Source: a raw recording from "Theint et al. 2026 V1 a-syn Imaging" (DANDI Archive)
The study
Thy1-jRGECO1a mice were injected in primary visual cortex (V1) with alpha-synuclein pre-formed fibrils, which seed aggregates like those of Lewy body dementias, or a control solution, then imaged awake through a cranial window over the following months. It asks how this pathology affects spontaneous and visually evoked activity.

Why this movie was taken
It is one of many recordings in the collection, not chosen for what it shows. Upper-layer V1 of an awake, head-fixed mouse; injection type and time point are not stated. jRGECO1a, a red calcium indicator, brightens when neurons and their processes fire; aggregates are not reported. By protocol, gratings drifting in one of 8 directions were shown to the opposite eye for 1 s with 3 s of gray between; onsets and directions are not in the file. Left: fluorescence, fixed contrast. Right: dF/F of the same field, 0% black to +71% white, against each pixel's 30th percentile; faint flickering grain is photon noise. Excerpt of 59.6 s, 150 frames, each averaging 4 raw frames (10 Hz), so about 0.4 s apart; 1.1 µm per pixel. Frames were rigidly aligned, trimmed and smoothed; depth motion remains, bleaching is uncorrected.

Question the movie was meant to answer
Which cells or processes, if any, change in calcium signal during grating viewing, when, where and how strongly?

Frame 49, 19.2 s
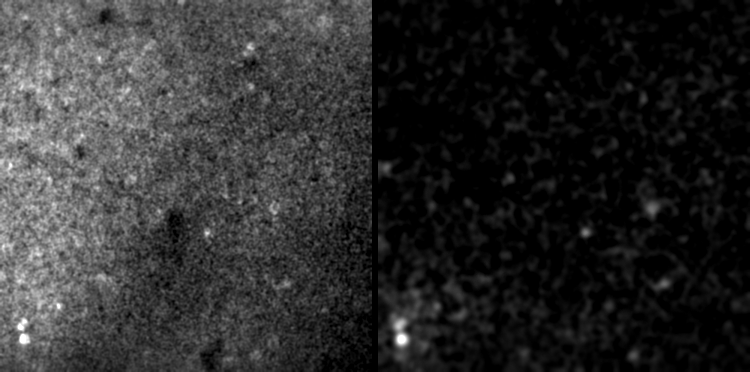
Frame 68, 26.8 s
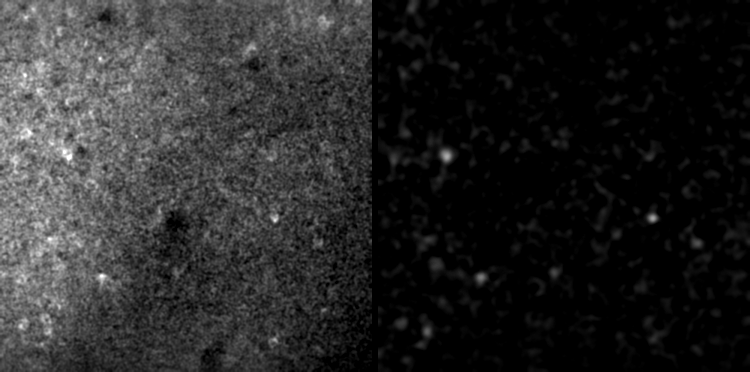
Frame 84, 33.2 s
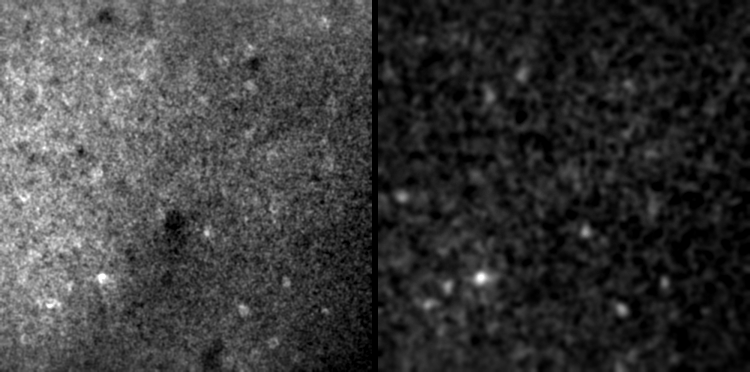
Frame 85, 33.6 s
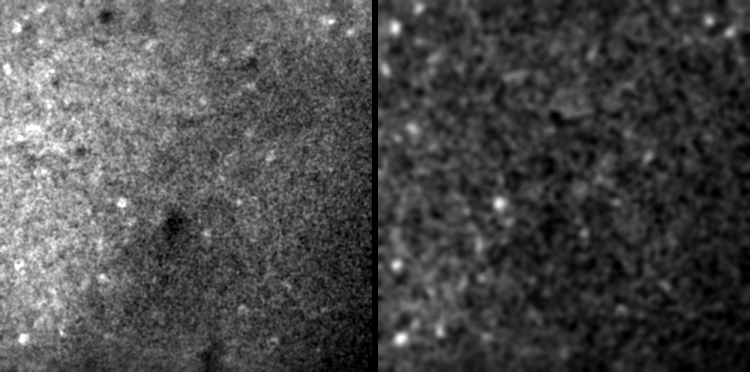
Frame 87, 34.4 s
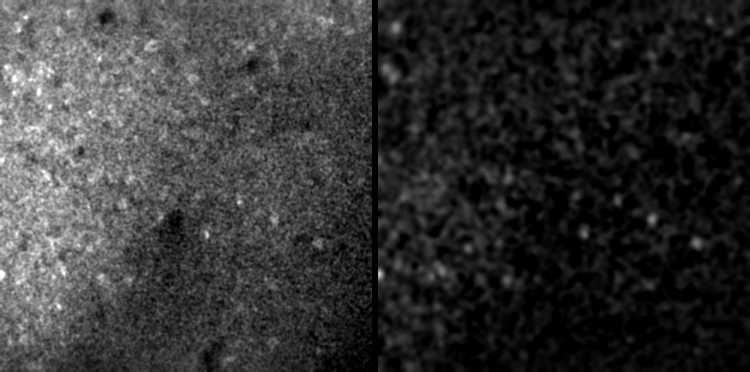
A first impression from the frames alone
One local patch bursts repeatedly off the 4 s rhythm, with some of the same somata and a raised halo of surrounding tissue. Frames: neighbouring somata and nearby tissue brighten together at about 18.8 to 19.2, 38.4 to 38.8 and 55.6 to 56.0 s while the opposite side is near baseline or only slightly raised. At least two somata appear to be shared by the 38.8 and 56.0 s bursts, and one of them returns at 57.6 s. The 19.2 s burst is led by a different adjacent pair, one of which seems to join at 38.8 s. Weaker raised patches occur in the same area at 35.6 and 45.6 s. Inference: a locally connected assembly reactivating, a shared axonal input, running-related input, or network hyperexcitability, which synuclein pathology could cause but which cannot be assigned here. Light from bright or out-of-focus somata could make part of the halo.

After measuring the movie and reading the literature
Local tissue flashes in mouse visual cortex
In an awake mouse shown gratings, one corner of the imaged visual cortex brightened three times in a minute as a patch about 0.12-0.15 mm wide, and similar patches in other places flashed in all five other movies checked, so the event looks like ordinary local activity rather than a special repeating cell group.

What could not be tested comes first: running, pupil, grating directions, treatment and depth are not in the file, so no cause can be assigned.

The first reader saw one corner of the field light up repeatedly, somata and surrounding tissue together. That is real. The three named bursts (frames 97, 140, 48) are the three largest local events of the movie, though only two pass a strict threshold. The tissue rises, not just the cells. With active somata masked, the corner still stands about 8-15% above the rest at the two largest bursts, and the rise is flat from 4 to 26 pixels from the nearest bright cell, then fades over more than 100 um. Glow from in-focus cells would fall off much sooner. Position and fine structure hold still. Light from cells above or below the plane remains possible.

The timing claim is thin. The field follows the 4 s stimulus cycle and the corner's own signal does not, yet two of three bursts sit in the tail of a field-wide response. One is clearly off-rhythm.

The interpretation fares less well. Cells do recur, but 4 of 22 shared between bursts is what the numbers per burst predict (3.56, p=0.52), and neuropil-subtracted pairs are no more correlated in the corner than elsewhere. That meets the first reader's own refuting condition for an assembly, with low power. On the other side, a larger share of corner cells than of other cells joins each burst, and the corner varies more than the other three. The second refuting condition, a halo made by the optics, is not met in-plane.

Nor is it special in kind. Local flashes of 66-217 um appear in 5 of 5 other movies, in darkness and with gratings, one from another mouse. The third-largest event beats every surrogate in 6 of 6 movies, the largest in 4 of 6; skewed calcium transients make this a weak test. Corners are favoured by removing the field mean, so the hot-spot impression is partly analysis. Averaging four frames hides onset order but could not make the bursts, which are visible before subtraction. In the one movie with matching tissue the corner is active again, not above chance.

The best reading is ordinary local neuropil activity, perhaps behavioural. V1 neuropil is known to fluctuate apart from the stimulus and to be more alike nearby (PMC5519560); what is added is single counted bursts. Synuclein hyperexcitability has no support, but is not excluded by the other movies, whose treatment is also unknown. The source paper could not be read.

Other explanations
1. Locally connected assembly reactivating: about 0.10. For: (300,36) and (268,57) recur; circular-shift p=0.018, which is inflated because the windows were chosen for activity. Against: identity and pair tests null. Power low: 22 cells, one minute.
2. Spatially patchy running, pupil or fidget input: about 0.10; could be the driver of the best explanation. For: burst 140 is off-cycle; locomotion-modulated cell clusters are published (PMC11888233). Not testable here.
3. Direction-selective or retinotopic grating response: about 0.04. Fits 48 and 97, not 140. Directions not in the file.
4. Synuclein hyperexcitability: about 0.03. No evidence for it; weakly against, because the bursts (12-18%) are of the order of field-wide peaks (about 15-20%), while V1 interictal events are orders of magnitude above visual responses (PMC5550430). Their presence in another mouse does not exclude it, since no movie's treatment is known.
5. Optics or processing: about 0.03 for the whole finding. In-plane soma scatter excluded; out-of-focus somata not excluded; depth motion unlikely. Averaging 4 raw frames hides order of onset within 0.4 s but cannot make a local rise. Percentile baseline, spatial median filter and smoothing set the apparent width in part. Removing the field mean enlarges residuals at edges (sd 0.0135 centre, 0.022 edge), so corners win in surrogates too (0.94 vs 0.88 observed): the hot-spot impression is partly made by the analysis, the bursts are not, being visible before subtraction. The 60 s excerpt of a 150 s recording limits the event count.

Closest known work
Nearest: PMC5519560 (opened, passages). Mouse L2/3 V1 neuropil patches with gratings: stimulus-independent neuropil fluctuations, correlation about 0.67 in quiet wakefulness, stronger for patches <60 um apart; cell pairs about 0.05. Same: neuropil fluctuates apart from the stimulus with a local part, and cells are weakly correlated. Differs: average correlations, OGB/GCaMP6s, gentle decay (~11% at 200 um). Left as new: single local bursts seen in jRGECO1a, counted in six movies.
PMC11888233 (opened, passages): locomotion-modulated L2/3 cell clusters aligned with M2-negative interpatches. Differs: somata, many trials, running measured.
PMC8376248 (opened, passages): V1 ensembles recurring over weeks; here reactivation is not supported.
PMC8643497 (opened, passages): cortical synuclein fibril model in S1, more activity, higher pair correlation only while whisking; no local patches in the passages read.
PMC5550430 (opened, passages): picrotoxin V1 interictal events, local but far larger.
PMC6181368 (opening only): the Thy1-jRGECO1a mouse.

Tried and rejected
Soma scatter as the halo: rejected in-plane. Lateral shift: rejected. Patch locked to the 4 s cycle: not found (R2 -0.015), while the same fold finds the cycle in the field mean. Repeating assembly: null. Unique to this patch or mouse: rejected. Hot spot above chance: not supported. Travelling wave: frame 95 upper left then 97 lower left is visible once; lag correlation is negative or near zero at all lags, though removing the field mean itself pushes it negative, so not supported rather than excluded. Two scripts crashed on formatting (a check gave no numbers; a check only the main movie); rerun as checks.

